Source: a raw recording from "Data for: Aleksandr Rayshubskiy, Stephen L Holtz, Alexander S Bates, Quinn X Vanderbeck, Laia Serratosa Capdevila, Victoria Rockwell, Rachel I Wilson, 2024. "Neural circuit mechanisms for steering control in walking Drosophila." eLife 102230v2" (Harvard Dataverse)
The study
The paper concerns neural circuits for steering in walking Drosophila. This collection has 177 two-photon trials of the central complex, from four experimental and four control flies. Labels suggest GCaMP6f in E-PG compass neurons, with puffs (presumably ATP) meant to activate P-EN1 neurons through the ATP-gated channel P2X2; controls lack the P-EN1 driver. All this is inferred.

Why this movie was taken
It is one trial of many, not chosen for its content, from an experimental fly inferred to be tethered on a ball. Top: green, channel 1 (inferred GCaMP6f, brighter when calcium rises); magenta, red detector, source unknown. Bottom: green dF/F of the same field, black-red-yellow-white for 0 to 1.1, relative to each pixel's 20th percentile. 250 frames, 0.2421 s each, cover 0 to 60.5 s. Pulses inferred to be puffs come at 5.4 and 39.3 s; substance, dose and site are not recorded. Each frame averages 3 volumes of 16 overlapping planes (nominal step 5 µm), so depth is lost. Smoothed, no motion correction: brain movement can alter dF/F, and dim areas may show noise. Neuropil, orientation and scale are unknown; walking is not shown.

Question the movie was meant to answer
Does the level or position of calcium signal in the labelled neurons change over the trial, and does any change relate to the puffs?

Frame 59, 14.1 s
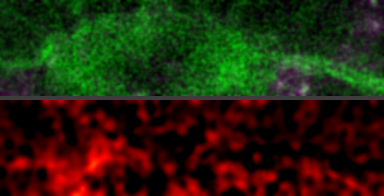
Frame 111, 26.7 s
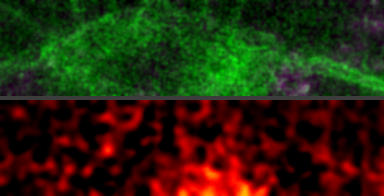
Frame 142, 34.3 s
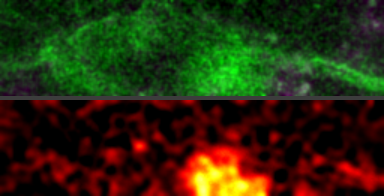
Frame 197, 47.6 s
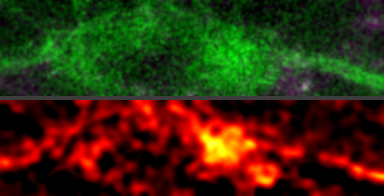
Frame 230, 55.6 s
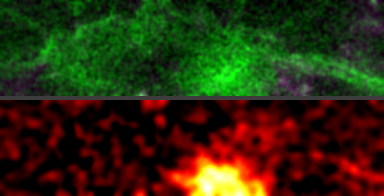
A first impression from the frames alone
Sweeps run one way: activity repeatedly starts low, climbs, vanishes high and restarts low. Seen: kymograph bands at about 27-29, 34-38, 39.6-43 and 44-47.5 s all slant upward, with no equally clear downward band. After 37.9 s and again after 43 s, the next strong signal is low, with no strong signal crossing to the opposite limb. Only one of these sweeps had a puff just before it. Established: an E-PG bump tracks heading, and bridge activity can leave one end and re-enter elsewhere. Inference: this could be repeated same-direction turning with a hidden return path, a wrap-around in the bridge, or a drift that resets to a preferred site. The mixed cause (one puffed, the others not) suggests the sweep is a network or behavioural property and the puff sets only its start.

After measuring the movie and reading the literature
Compass bump climbs brightly; its way back is unclear
In this fly the spot of activity in the brain's compass ring climbs one side again and again and then reappears low; the return is dim and could be a move back or a jump, and both fit the bump movements the authors already describe.

The evidence against a simple story comes first. I initially read the returns as ordinary movement back down the same limb. A power test does not support that: at 42.6-44.5 s the pixels fit a fade high and a new start low better than a moving bump, and a smooth move there would have been recognised in all 60 simulations. At 37.5-39 s the test has no power, and its preference for movement at 49.4-52.1 s is weak. How many descents are counted also depends on the threshold: 0 to 4 in the reader's window.

The climbs are solid. The patch is part of the E-PG heading bump: the mean image is ring-like, and the paper says the ellipsoid body was imaged during ATP puffs onto P-EN1 dendrites in the bridge, so a wrap within the bridge falls away. In the window four of four sweeps climb, at every one of twelve settings, and a moving bump fits all four better than a cross-fade, one narrowly. In-plane brain motion is sub-pixel for the first three, growing only from about 47 s.

'One way' is therefore true of bright signal in the window, but not established for the bump itself. At the standard setting position falls three times there and six times in the movie, more dimly than it rises. The biggest fall, 47.7-55 s, comes just after the window and partly overlaps a brain shift. Over two trials, moving bump fits better in three of seven descents and cross-fade in four. The sister trial without puffs also has repeated climbs (12 up, 8 down). Other flies could not be tested for this.

A hidden lap is unlikely but not excluded. The left limb stays near baseline in the gaps, though it reached 0.71 when the bump was there. The lower ring is outside the frame. All planes are averaged, so depth movement or arbors lighting in sequence at different depths cannot be tested.

The puff link is better supported. Both puffs here are followed by a low start; in fly 22, nine of nine puffs brighten the lower right, against one of seven in the control. The authors report that the bump tends to jump to one location and often moves by itself. Unpuffed climbs support the reader's view that a puff sets only a start.

Brightness on the climb exceeds that on the return in this trial (0.62 against 0.47), is marginal in the sister trial and absent in two fly 22 movies. Cause, turning included, is untested without ball data. What remains new is descriptive detail on one fly.

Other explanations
(1) Fade high and restart low, as the first reader suggested (drift that resets): favoured at 42.6-44.5 s, untestable at 37.5-39 s, disfavoured at 47.7-55 s. About 45% as the usual return in the window.
(2) Dim movement back down the same limb: for, position falls at the standard setting and the 47.7-55 s fit; against, the 42.6-44.5 s fit and threshold dependence. About 40%.
(3) Hidden lap round the ring: left limb near baseline in the gaps, and the remainder would have to be crossed in about 1-2 s; the lower ring is outside the frame and the roof responds weakly, so not excluded. About 10%.
(4) Wrap in the protocerebral bridge: contradicted by Methods (ellipsoid body imaged) and the ring-like mean image.
(5) Brain motion or projection: in-plane shift is sub-pixel during the first three climbs and grows from about 47 s. z movement, or arbors at different depths lighting in sequence, is untestable in this projection. About 5%.
Rivals 1-3 are forms of the return and can coexist with the best explanation.

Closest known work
Nearest: PMC12279373 (opened), same data. Same: jump to a repeated site after a P-EN1 puff, return in 40% of trials, spontaneous bump movement. What is left: the unpuffed bright climbs with a dim or missing return in fly 19, which is descriptive detail. PMC5440168 (opened, passages): E-PG bump tracks rotation in darkness, with drift; no puffs. PMC10881397 (opened, passages): flies correct visual jumps toward a goal and strong feedback is predicted to overshoot and oscillate; other cells. PMC10881393: abstract only. Green et al. 2019, cited by the source for the method, was not found.

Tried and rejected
My first claim that the bump plainly rocks both ways: withdrawn after the power and threshold tests. Full-ring phase in fly 19 and direction counts from it in other flies: unreliable. Lag asymmetry as proof of one-way travel: not specific; significant in 4 of 5 movies, including the control (0.43, p=0.015). In-plane motion as the cause: rejected for the first three climbs. Brightness by direction as a rule: not repeated in fly 22. fly19_trial11: unusable.

